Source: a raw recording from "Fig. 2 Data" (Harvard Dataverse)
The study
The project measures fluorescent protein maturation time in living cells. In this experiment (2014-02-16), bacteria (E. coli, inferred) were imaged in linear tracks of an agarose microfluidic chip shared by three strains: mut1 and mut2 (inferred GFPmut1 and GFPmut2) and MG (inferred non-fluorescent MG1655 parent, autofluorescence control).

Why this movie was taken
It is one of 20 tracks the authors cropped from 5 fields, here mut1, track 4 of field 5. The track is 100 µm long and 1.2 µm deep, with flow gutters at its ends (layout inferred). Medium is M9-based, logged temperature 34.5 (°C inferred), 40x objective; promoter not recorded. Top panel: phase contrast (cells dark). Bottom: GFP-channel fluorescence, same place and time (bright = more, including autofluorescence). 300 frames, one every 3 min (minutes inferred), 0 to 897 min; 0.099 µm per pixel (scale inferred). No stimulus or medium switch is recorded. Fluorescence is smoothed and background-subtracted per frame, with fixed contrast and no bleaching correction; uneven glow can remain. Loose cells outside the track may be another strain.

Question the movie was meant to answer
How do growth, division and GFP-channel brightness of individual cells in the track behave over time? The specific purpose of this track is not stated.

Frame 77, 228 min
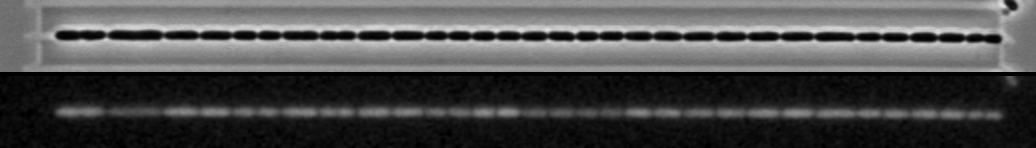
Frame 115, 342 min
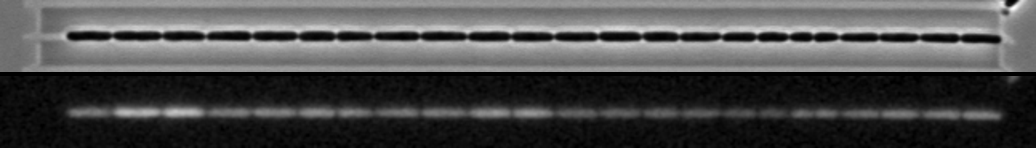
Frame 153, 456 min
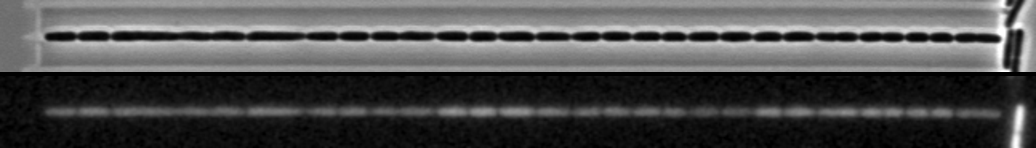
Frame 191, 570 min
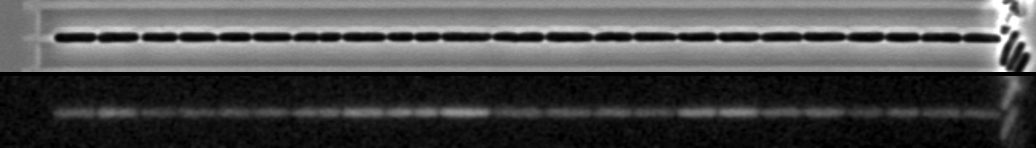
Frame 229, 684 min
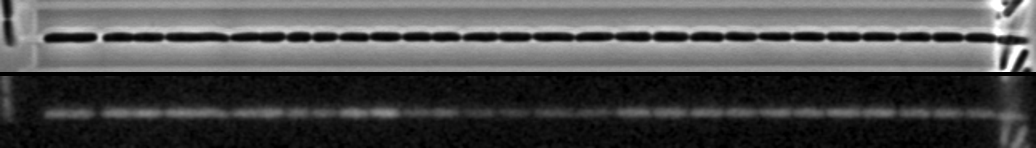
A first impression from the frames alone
Both conspicuous division delays occur in bright cells. Seen: the cell that passed 8 µm at about 285 min was among the brightest, and kept its GFP level while growing. Independently, an inner cell near the restricted end brightened from 744 min, delayed division to about 8 µm, and split at 759 min into two of the brightest cells. Those daughters, about 6 µm each at 777 min, had divided by 780, a cycle near 21 min. Inference: delayed division and a higher GFP concentration may share a cause, such as a change in gene dosage or cell state. Simply being longer should not raise concentration. Counter-evidence: the eight bright cells at 873 min divide at ordinary sizes, so brightness does not by itself imply delay. With two cases this may be chance.

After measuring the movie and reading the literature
Late-dividing bacteria are not generally the brighter ones
Two unusually long, late-dividing bacteria in this movie really were bright with GFP, but a third faded as it lengthened, and across 1,635 tracked cell cycles in five movies brightness did not measurably predict a cell's length or age at division; a link limited to the very rarest, longest cells cannot be excluded.

What failed or could not be done comes first. Gene dosage and cell state, the proposed causes, cannot be measured here, and the source paper could not be opened. The reader's association did not survive the test over all cycles or the test corrected for birth length.

Bacteria in these tracks grow in single file, doubling in about 33 min and dividing near 5 um. The reader saw two cells overrun this length, noticed both were bright, and proposed a shared cause. Both cells are real. The first grew from 2.3 to 8.7 um over 87 min, always among the six brightest. The second reached 7.8 um in 48 min and produced the two brightest cells. It was already bright when born at 711 min; its mother had brightened from about 690 min. Its daughters' 24-min cycle is usual for cells born that long.

A third lineage was missed. It began as one of the brightest cells, was still eighth at 8.3 um, and fell below the median by 12 um. A shallow pinch makes its exact length uncertain. Cells of 9.3 and 9.8 um that were dim throughout occur in two other GFPmut1 tracks, and over-long cells occur in the one GFP-free track opened.

Over 1,635 interior cycles in five GFP movies, GFP rank was unrelated to division length (rho -0.04, -0.10 to 0.03) or duration (0.02, -0.05 to 0.09); known relations appear strongly in the same tables. Among the slowest 5% for their birth length, brightness at birth was ordinary: 19 cycles in the main movie, 68 in the four others.

Several results lean the reader's way. Of 11 cycles reaching 7 um, 6 were above the 75th brightness percentile and 2 below the 50th. In the main movie 15 cycles above 6.5 um were born bright (p=0.011), but 25 in the others were not (p=0.72). In the others, 44 cycles of 54 min or more were born slightly bright (p=0.018), but these were short-born cells that divided short, and the signal goes once birth length is considered. None is corrected for about 50 tests.

Display, smoothing and position effects are too small to make 1.5-1.8x contrasts, but choosing two striking cells from over 400 cycles could create the pattern. My reading, at about 75%, is coincidence. A link confined to the rarest events, about 10%, is not excluded. Rare elongation in fast-growing E. coli is already known (PMC5367290); what is added here is a null test in this dataset.

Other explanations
A. Shared cause (gene dosage or cell state) acting in rare events only: about 12%. For: the tail results above; all three main-movie long interior lineages were born bright. Against: no graded relation, no birth-length-corrected tail. During withheld division relative GFP rises (223, 735, other3 342), falls (374, other4 57) or stays flat (other3 299, other4 11). Gene dosage was not measurable here, so the mechanism is untested.

B. Small-born cells both slow and slightly bright: about 6%. Fits the raw >= 54 min signal, which vanishes after birth-length correction, but not cases 1 and 2.

C. Optical or processing artefact: about 3%. Blur would lower short cells, but the interior measure changes only +0.02 to +0.03 log units from mother to daughters, and track 374 dims with length. GFP readout varies with position by up to about 15% in main and 30% elsewhere, too little for 1.5-1.8x; percentiles in checks are position-corrected.

D. GFP burden delays division: about 2%. Growth rate vs GFP rho -0.15 to 0.00 in GFP movies, but -0.27 in MG with no GFP, so this measure has a non-GFP component. MG division length also correlates with its faint signal (-0.23), a warning about weak correlations in these data.

E. Special fast recovery of daughters: not needed; 24 min is usual for their birth length (n=3).

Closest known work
PMC5367290 (opened, passages) is the nearest. Same: in fast-growing E. coli MG1655 most cells divide normally while elongated cells arise rarely; mother-machine cells with plasmid eGFP reach about 7-12 um; proposed cause is replication-fork stalling and RecA/SulA. Different: those mother-machine filaments follow hydroxyurea (12 um in delta-recA), and the passages read do not relate eGFP level to elongation. Left as new here: only a null test of GFP level against division delay in this dataset.

PMC7932692 (opened, passages). Same: single E. coli every 3 min; size and cycle time keep memory for several generations, GFP concentration only about two. Different: sister pairs, no test of bright long cells.

Not opened, abstracts only: PMC6018433 (anomalous long growth events in wild-type bacteria); PMC6890467 (double adder); PMC5369309 (length and constitutive YFP over 70 generations, where the test could be repeated).

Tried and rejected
Tests the claim needs: (a) regression over all cycles - run, null; (b) birth-length-corrected delay tail - run, null; (c) family control - run as within-family demeaning, not a fitted random effect: birth GFP vs residual duration -0.04 [-0.15, 0.07] main, 0.065 [-0.008, 0.138] others; (d) mother's GFP vs daughter's residual length and duration - |rho| <= 0.04 (n=293 and 1171); (e) repeat in other tracks and MG - run; (f) gene dosage or cell state - cannot be run.

Other weak signals: pooled birth GFP vs added length -0.06 [-0.124, -0.004], opposite to delay; pooled within-cycle GFP rise vs division length +0.07 [0.01, 0.13], for the reader, but +0.12 [0.03, 0.21] in MG without GFP, so probably not GFP-specific; the same rise vs duration -0.11 [-0.17, -0.05].

Sensitivity: a 0.5 um length difference from dimmest to brightest would move pooled rho from -0.06 to +0.14; 0.1-0.2 um would be missed.

Limits: septum threshold; segmentation 'merges' (10 in other2, 24 in other6) make the MG long-cell count less certain; cells leaving the track before dividing are omitted from cycle statistics; in-frame percentiles in checks (track lists) are not position-corrected; three listed movies not opened. The decoded GFP is 8-bit, smoothed and bleached uncorrected; ranks within frames guard against drift, not against blur.

